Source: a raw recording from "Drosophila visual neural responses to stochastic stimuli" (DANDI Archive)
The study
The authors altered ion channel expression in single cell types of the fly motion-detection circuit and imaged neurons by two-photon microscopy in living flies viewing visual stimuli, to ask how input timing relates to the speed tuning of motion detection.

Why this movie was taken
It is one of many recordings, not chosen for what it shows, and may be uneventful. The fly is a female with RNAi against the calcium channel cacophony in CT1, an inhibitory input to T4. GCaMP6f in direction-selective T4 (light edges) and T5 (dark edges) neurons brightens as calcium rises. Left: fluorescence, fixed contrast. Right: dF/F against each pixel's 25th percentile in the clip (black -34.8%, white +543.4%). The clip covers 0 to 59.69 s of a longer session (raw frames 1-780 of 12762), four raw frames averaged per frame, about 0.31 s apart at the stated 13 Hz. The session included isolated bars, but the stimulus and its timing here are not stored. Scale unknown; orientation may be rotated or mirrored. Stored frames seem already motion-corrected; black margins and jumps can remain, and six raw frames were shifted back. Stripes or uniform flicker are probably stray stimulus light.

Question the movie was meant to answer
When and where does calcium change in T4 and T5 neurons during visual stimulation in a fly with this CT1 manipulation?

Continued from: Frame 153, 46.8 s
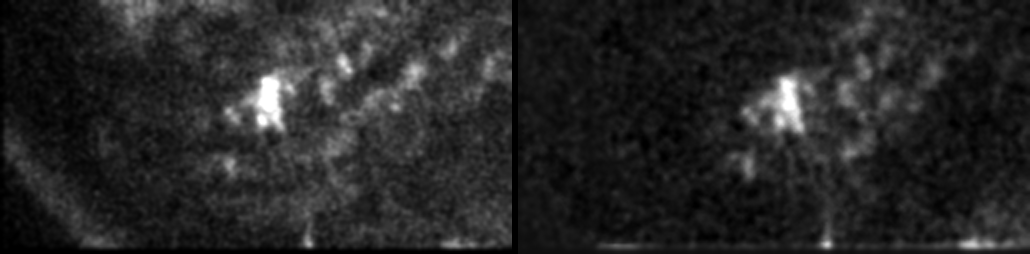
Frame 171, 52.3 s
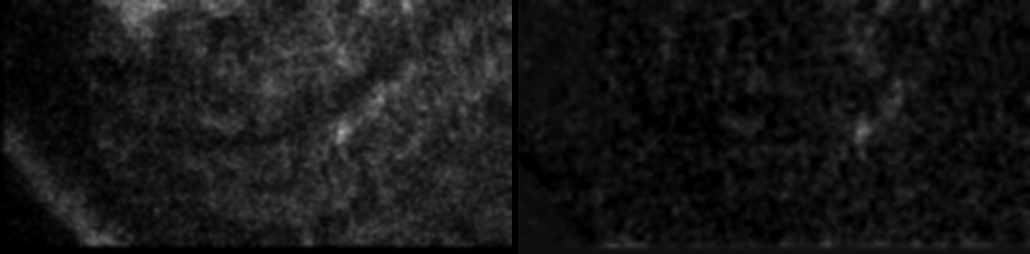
The T4/T5 population completes a sweep toward the oblique strip, then gradually falls quiet. By 47.7 s the dominant upper-band cluster has narrowed to a still-bright forked structure at about two-thirds of its peak, while calcium has reached a looping chain and clustered terminals closer to the strip. This supports the direction seen from 45.8 s and fits an edge crossing successive columns.

The lower band follows: its arc activates by 47.7 s, and by 48.6 s its strongest patch lies nearer the strip. That diffuse patch outlasts the upper terminals, remaining at 49.5 s, so its drive probably ended later or it belongs to another layer. The strip stays at rest even as the front approaches. The stray background keeps falling until about 50 s, so a dark edge is probable, and a strip of T4 dendrites would be expected to ignore it.

From 49.8 s a compact terminal and short row just beyond the seam respond, with a fine process beside them at 50.2 s, probably an axon. The terminal peaks at 50.5–50.8 s and persists to 52.3 s, perhaps through spontaneous or weak local drive. The surrounding tissue stays slightly raised until about 51 s and is nearly back to rest by 52 s.

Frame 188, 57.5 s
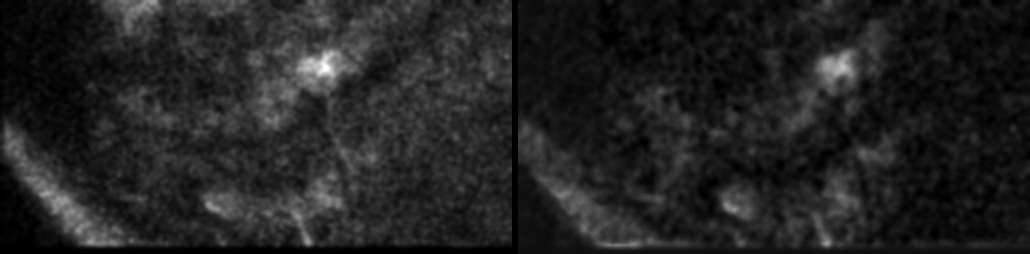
The T4/T5 population rests almost completely for about three seconds, then calcium starts near the oblique strip and is handed outward. The terminal beyond the seam is silent by 53.2 s, and dF/F stays near noise through 56.3 s with the stray background at its floor, so drive was probably absent or below what GCaMP6f reports.

At 56.6 s calcium rises in an elongated upper-band patch near the strip, with a small lower-band spot. That patch peaks at 56.9 s, when a neighbour farther along also lights up. By 57.2 s activity runs along the band, and by 57.5 s a compact cluster beside the seam dominates while the first patch has fallen by more than half. Two lower-band groups and a stalk, probably an axon, are also active. A fine process running from near the cluster across the seam is visible, but its dF/F is weak, so sharper focus may have revealed it.

This orderly outward handover fits an edge crossing the map. The strip rises slightly at 56.6 s and more than doubles by 56.9 s, half a second before the cluster by the seam, then begins to shift toward its lower end. It thus leads the more distant terminals here, as dendritic input would.

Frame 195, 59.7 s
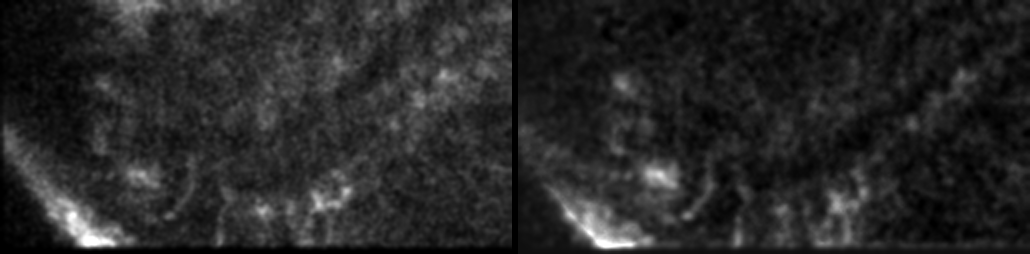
The T4/T5 population completes another outward sweep, and a new group then activates near the oblique strip. The upper-band cluster and a fuller lower-band arc are active together at 57.8 s. Calcium appears beyond the seam at 58.2 s, is strong there by 58.5 s and forms a chain by 59.1 s, as the upper cluster fades. This repeats the 8.6–9.8 s order and fits an edge crossing the map. The fine process joining the two bands gains clear dF/F at 58.2–58.5 s and fades with the cluster, so it probably did carry calcium, not just sharper focus.

Within the strip, the upper end falls toward rest from 57.8 to 58.8 s while the lowest end stays high, as successive dendrites would respond; the tissue barely shifts until about 59 s. The lower end strengthens again from 59.4 s, when a curved, probably axonal process also becomes visible, and at 59.7 s a compact terminal patch switches on, much as at 11.1 s, perhaps beginning a second front.

The stray background starts climbing again during this sweep, so the display is probably brightening and light edges driving T4 are likely. The clip thus ends mid-response. Without the stored stimulus or a control, it shows recurring travelling activity but not what CT1's knockdown changes.

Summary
T4 and T5 neurons compare delayed inputs from neighbouring points in space and send axons to retinotopic, direction-specific lobula plate layers. GCaMP6f probably reports their terminals here as curved bands, with an oblique strip that may be dendritic. After a brief burst at 0.3 s the neurons rested, and one small group responded at 7.7 s. Calcium then swept outward, away from the strip, at 8.3–10.2 s and again at 11.1–13.8 s, with groups falling silent behind each front. After a lull with scattered responses, another outward handover ran at 23.1–26.8 s. An outward sweep at 32.0–34.2 s was followed directly by one toward the strip (34.5–35.7 s). One forked group stayed active at 40.3–44.0 s. Another sweep toward the strip ran at 45.8–49.5 s, then near silence until an outward sweep at 56.6–59.1 s and new activity near the strip at 59.4–59.7 s. Edges crossing the visual field probably drove these sweeps: the even background outside the tissue rose at about 8–13, 32.5–38 and from 57 s, and fell at about 20–26 and 45.5–50 s, like stray light from a display brightening and darkening.

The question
The movie answers this partly. It shows when and where calcium changes: in small terminal groups, then in ordered sequences along the bands and beyond the seam, with thin, probably axonal processes and the strip also active. The clearest evidence is at 8.3–13.8, 23.1–26.8, 32.0–35.7, 45.8–49.5 and 56.6–59.7 s; 5–7 and 53.2–56.3 s show near rest. Between about 15 and 20 s and again at 38–45 s, much of the remaining raised dF/F is stray light, not calcium. The stimulus is not stored, but the background gives its probable brightness, and four other flies imaged in the same kind of session, two of them genetic controls, show population responses in the same time windows (correlation of their average with this fly 0.86, at most 0.43 when misaligned by about 3 s or more). The sweeps are therefore locked to the stimulus and are not products of the cacophony knockdown in CT1. Whether the knockdown alters their size, timing or tuning cannot be judged from a few flies without known speeds and directions. One label covers T4 and T5, and layer identity is inferred.

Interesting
First, the strip seems to respond only to brightening. It rises about threefold in all three brightening periods and not in the two darkening ones, when diffuse neuropil in the opposite corner rises by about 50–90% instead (about 20–25% during brightening). T4 prefers light edges and T5 dark edges (PMC5582866), with dendrites in medulla and lobula respectively (PMC6338461), so the strip may be T4 dendrites and the corner T5 dendrites. This also explains why the strip did not accompany every terminal response. Moderate confidence for the strip, lower for the dim corner. Test: present light and dark edges separately with a neuropil marker.

Second, activity reversed direction within about 0.3 s, outward until 34.2 s and toward the strip from 34.5 s, within one continuous brightening. Oppositely tuned layers may have been engaged in turn. I am confident of the reversal, less of the layers. Test: register the plane to a layer marker and present edges in opposite directions.

Third, a forked terminal group stayed bright for nearly four seconds (40.3–44.0 s) while its neighbours quietened and the background was steady, longer than GCaMP6f decay alone should last. Calcium entry probably continued, from spontaneous firing or a local stimulus. Moderate confidence. Test: image in darkness, then with local bars, in control and knockdown flies.

